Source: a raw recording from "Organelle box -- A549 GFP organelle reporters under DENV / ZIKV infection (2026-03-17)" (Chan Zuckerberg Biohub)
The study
Live A549 human lung adenocarcinoma cells, each well carrying one GFP-tagged organelle marker, were imaged in 3D every 6 h on a spinning-disk confocal, either uninfected (two replicate wells) or infected with dengue or Zika virus.

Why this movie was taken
It is one field of the uninfected control, well A4, for comparison with infected wells; this marker was filmed in 17 uninfected fields (wells A4, B4) and 9 dengue fields (C4). It was not chosen for what it shows and may be uneventful. Two grey panels show the same field: left, GFP-tagged SLC3A2, a plasma membrane marker; right, label-free phase, one plane, reconstructed from brightfield. Five frames, at 0, 6, 12, 18 and 24 h after the first frame; 0.353 µm per pixel. GFP is a maximum projection that may not span the cells' whole depth, reduced in size and shown with gamma 0.7 and fixed contrast; the brightest parts can saturate. Bleaching, drift and focus are uncorrected. Cells can move, divide or detach unseen between frames. Fields of one well may overlap and are not independent replicates.

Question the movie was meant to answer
Without virus, do cell number, cell shape and the SLC3A2 signal change over 24 h, and if so how?

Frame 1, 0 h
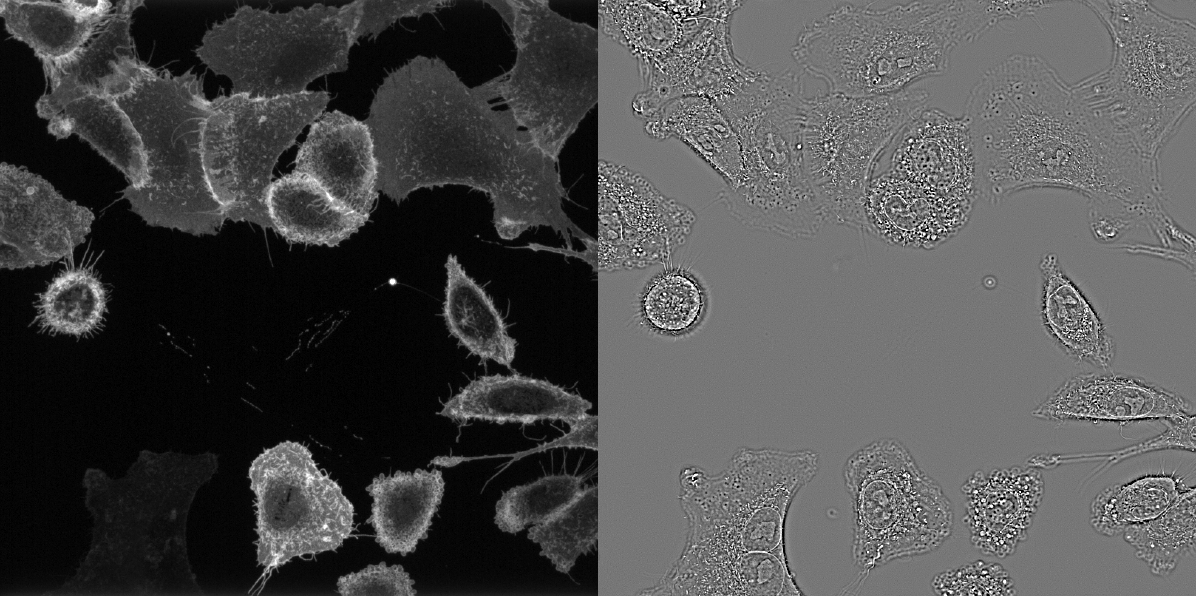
SLC3A2 (CD98hc, 4F2hc) is a single-pass glycoprotein that pairs with light chains such as LAT1 and xCT, bringing these amino acid exchangers to the cell surface; it also binds integrin β tails, linking nutrient supply to adhesion. Its GFP tag therefore outlines the plasma membrane of these A549 cells, and this uninfected well tests how much cell number, shape and signal drift without virus.

The culture is subconfluent, with cells bordering a large open area. SLC3A2 marks surface ruffles, microvilli and filopodia. Broad, thin cells look dim and compact ones bright, probably partly because steep or ruffled membrane packs more label into one optical plane; a maximum projection keeps only the brightest plane and does not add up a tall cell's layers. Spreading alone hardly explains the very faint cell or cells at the lower edge, clear in phase with two nuclei but about fourfold dimmer than other flat cells; they probably express less tagged protein.

One cell at the edge of the gap is spherical and bristles with fine processes, some reaching its neighbour. This suggests mitotic rounding on retraction fibres, although no chromosomes are labelled and loosening adhesion could look similar. Beaded SLC3A2-positive lines lie on bare substrate where phase shows no cell; they are probably membrane left by retraction fibres, implying that cells recently crossed or withdrew from the gap.

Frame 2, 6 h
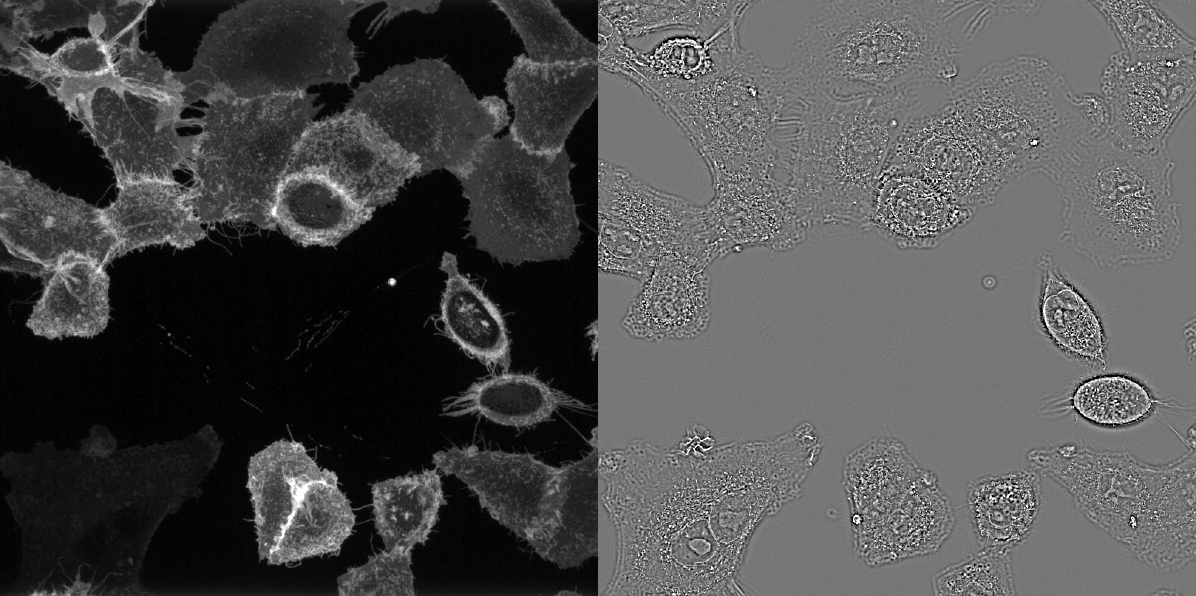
Without virus, these cells keep cycling between compact and spread shapes, and the open area shrinks only slightly: cells cover about 62% of the field, up from 57%, mainly because flat cells have spread at its margins. The spherical cell at the gap edge has flattened against its neighbour, so its rounding was reversible. That fits mitotic exit, but I cannot identify a sister, so division stays unproven. In the compact pair at the upper margin, one cell has spread and dimmed slightly while its partner stays tall and bright-rimmed, weakly supporting the idea that flattening smooths out folded, SLC3A2-rich membrane.

A cell below the gap now carries a bright branching SLC3A2 ridge across its middle. This is probably abutting membranes between new daughters, though ruffles or an overlapping cell could look similar. One of the two spindle-shaped cells beside the gap has shortened into an oval on retraction fibres, perhaps before mitosis; the other keeps its shape and shows a lobed or paired nucleus in phase.

The faint binucleate cell has spread yet stays three to five times dimmer than equally flat cells, favouring low expression. The substrate trails have not moved, as expected for shed, adherent membrane, but they are slightly fainter.

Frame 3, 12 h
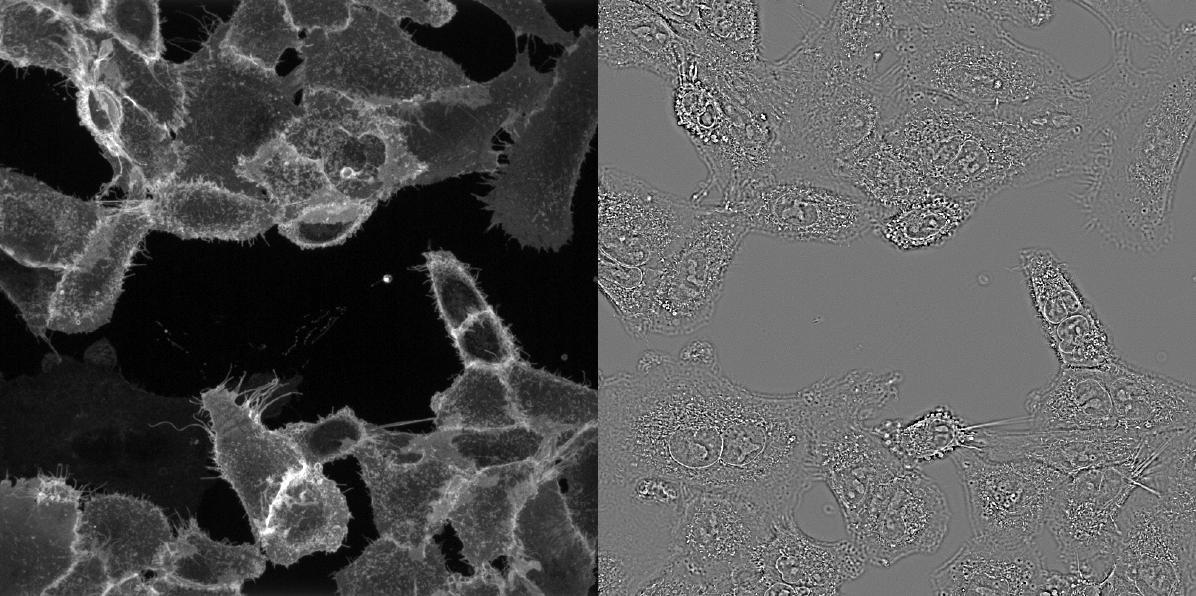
Without virus, the population is probably growing by division as well as by cells moving in. The spindle cell that kept its shape beside the gap is now two cells in a row, with an SLC3A2-lined border between them; in phase each side holds a paired or lobed nucleus, as the single cell seemed to at 6 h, so an abnormal nucleus was probably passed on or formed again. Just below, where the oval cell stood on retraction fibres, two flat cells sit side by side, each with one nucleus, which supports the earlier guess that it was entering mitosis. Both divisions are inferred, because migration over 6 h could produce similar pairs. Cells arriving along the lower margin probably came from outside the field.

The bright-ridged unit has pulled into two differently shaped cells that still share the ridge. Each has its own nucleus where one was visible at 0 h, supporting abutting membranes and a division. One is elongated, with long fibres at its free end.

The gap is now narrowing quickly, chiefly from below, and cells cover about 78% of the field. The faint binucleate cell has advanced into it, both nuclei moving too, and remains dim. Substrate trails persist in the open gap, dimmer than at 0 h, but are no longer distinguishable where cells have advanced.

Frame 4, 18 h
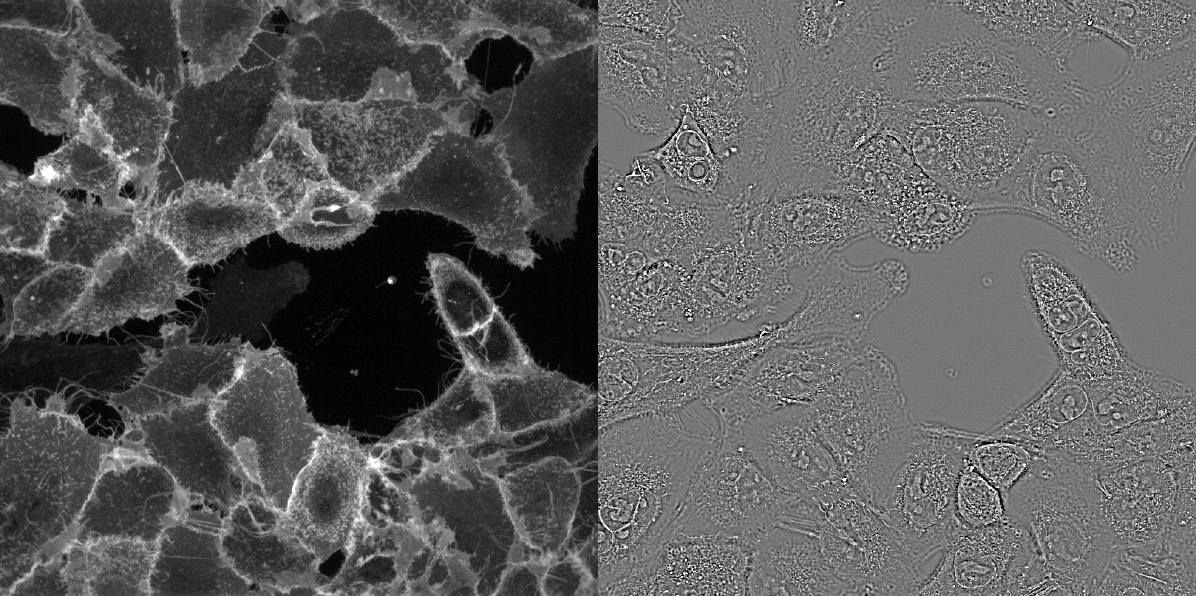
The uninfected cells are closing the gap by spreading and crawling, and the culture is approaching a continuous sheet. The advance is fastest on the left, where the upper and lower groups now nearly meet across the faint cell's territory. There, faint membrane shows as a lamella entering the gap and a strip at the left edge, with bright cells between. The binucleate cell has probably been stretched and overlapped, though two faint cells are possible.

The elongated cell has exchanged its long fibres for a broad, thin margin, while the SLC3A2-rich ridge with its compact partner persists. That favours a lasting cell contact over a transient ruffle. The spindle-derived pair also keeps its shared border.

The compact cell below the gap is gone from its place, and two small compact cells lie just to its right in phase. They may be daughters, but movement is not excluded. SLC3A2 shows no general loss, and the remaining trails stay fixed in open substrate.

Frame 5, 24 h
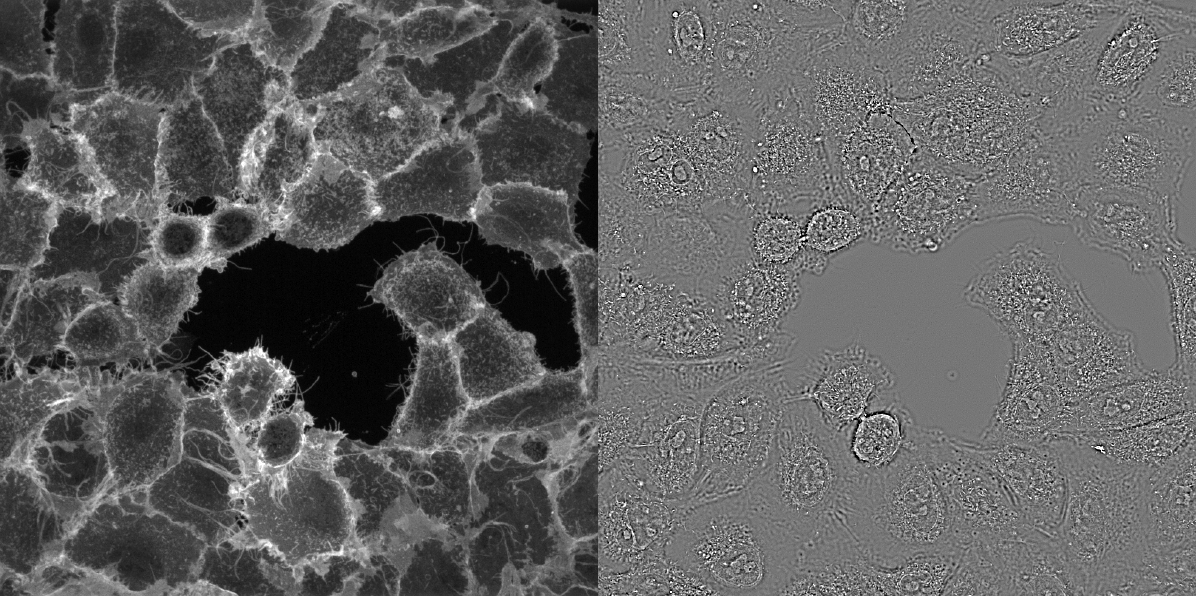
Uninfected cells are still probably dividing, but gap closure is uneven: cells advance on one side while the other side opens again. Two pairs of small, compact cells now border the gap, one at its upper left and one at its lower left, where an elongated cell and a broad flat cell stood at 18 h. Each pair is probably new daughters that have not yet respread, although contraction and migration could look similar. Three of the four have dark, SLC3A2-ringed centres, which may mean the projection misses the tops of these tall cells; the fourth is already putting out a ruffled, bristling margin.

The faint lamella has withdrawn from the gap, leaving only a trace, and the lower-left edge has pulled back, so the 18 h advance there was partly temporary. On the opposite side the spindle-derived pair has spread into broad neighbours and, with cells at the right margin, taken more ground than was lost, so the open area still shrinks a little overall. The two small cells below are no longer distinct, as expected if they flattened. The shared ridge is not recognisable, so it was not permanent.

Over 24 h the culture became denser and constantly changed shape. SLC3A2 per covered area rose rather than fell, while the shed trails faded to less than half their starting brightness.

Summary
SLC3A2 brings amino acid exchangers to the cell surface and binds integrin tails, so its GFP tag marks the membrane these A549 cells fold, spread and leave behind. At 0 h a subconfluent culture, covering about 57% of the field, bordered a large gap. By 6 h a spherical cell had flattened, an oval cell had rounded on retraction fibres, and a bright ridge crossed one cell; the gap had shrunk only slightly. At 12 h, paired cells at the former spindle-shaped, oval and ridged cells suggested division, and cells had filled in along the lower margin. By 18 h the upper and lower groups nearly met on the left, with a faint lamella reaching into the gap. At 24 h that lamella had withdrawn and the lower-left edge had retreated, but the spindle-derived pair had spread into the gap from the other side, and two compact pairs at its edge were probably new daughters. Compact cells kept bright SLC3A2 rims and flat ones looked dimmer, consistent with membrane geometry shaping the projected signal. Growth and crawling left a nearly continuous sheet, covering about 92% of the field, around a smaller gap.

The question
Partly. Cell number rises clearly, from about 22 to about 50 by an approximate count in phase that includes cells cut by the edge. Likely divisions appear in every interval, and entry from outside also contributes, but their shares cannot be separated at 6 h intervals. Individual cells change shape reversibly throughout, and the population shifts from separated cells at 0 h to a packed sheet with many shared borders at 18 and 24 h. SLC3A2 stays at the surface without general loss: total signal rises about 2.5-fold, roughly in step with cell number, and signal per covered area rises by about half as the cells pack. Whether its amount per cell changes is unresolved, because shape, overlap and bleaching affect the projection. Two other uninfected fields, one from each well, also filled in (about 41 to 79% and 65 to 82% cover) without losing SLC3A2, but started at different densities.

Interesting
1. Beaded SLC3A2-positive trails stay fixed on bare substrate from 0 to 24 h but fade steadily to less than half their brightness, while the cells do not dim. They could be retraction-fibre remnants or migrasomes. I am fairly sure they are adherent membrane, but unsure which kind; slow rupture or bleaching without resupply could explain the fading. Minute-scale imaging with a tetraspanin marker, and a light-dose control, would test this.

2. One binucleate cell is three to five times dimmer than equally flat neighbours (0 to 12 h), yet still spreads. It may express little tagged SLC3A2, and its two nuclei could follow failed cytokinesis or fusion. The spindle cell beside the gap also had a lobed or paired nucleus at 6 h, and both cells of the pair that replaced it did at 12 and 18 h, so abnormal nuclei occur here without virus. Antibody staining for total SLC3A2, a DNA dye and lineage imaging would help.

3. A bright SLC3A2 ridge persists between two cells from 6 to 18 h and is unrecognisable at 24 h. Its brightest parts saturate at more than three times the flanking membrane. A maximum projection does not add layers at different heights, so I favour a steep, ruffled contact packed within one optical plane over simple stacking, with low confidence; true enrichment remains possible. Comparing SLC3A2 with a neutral membrane marker in z-sections would distinguish them.

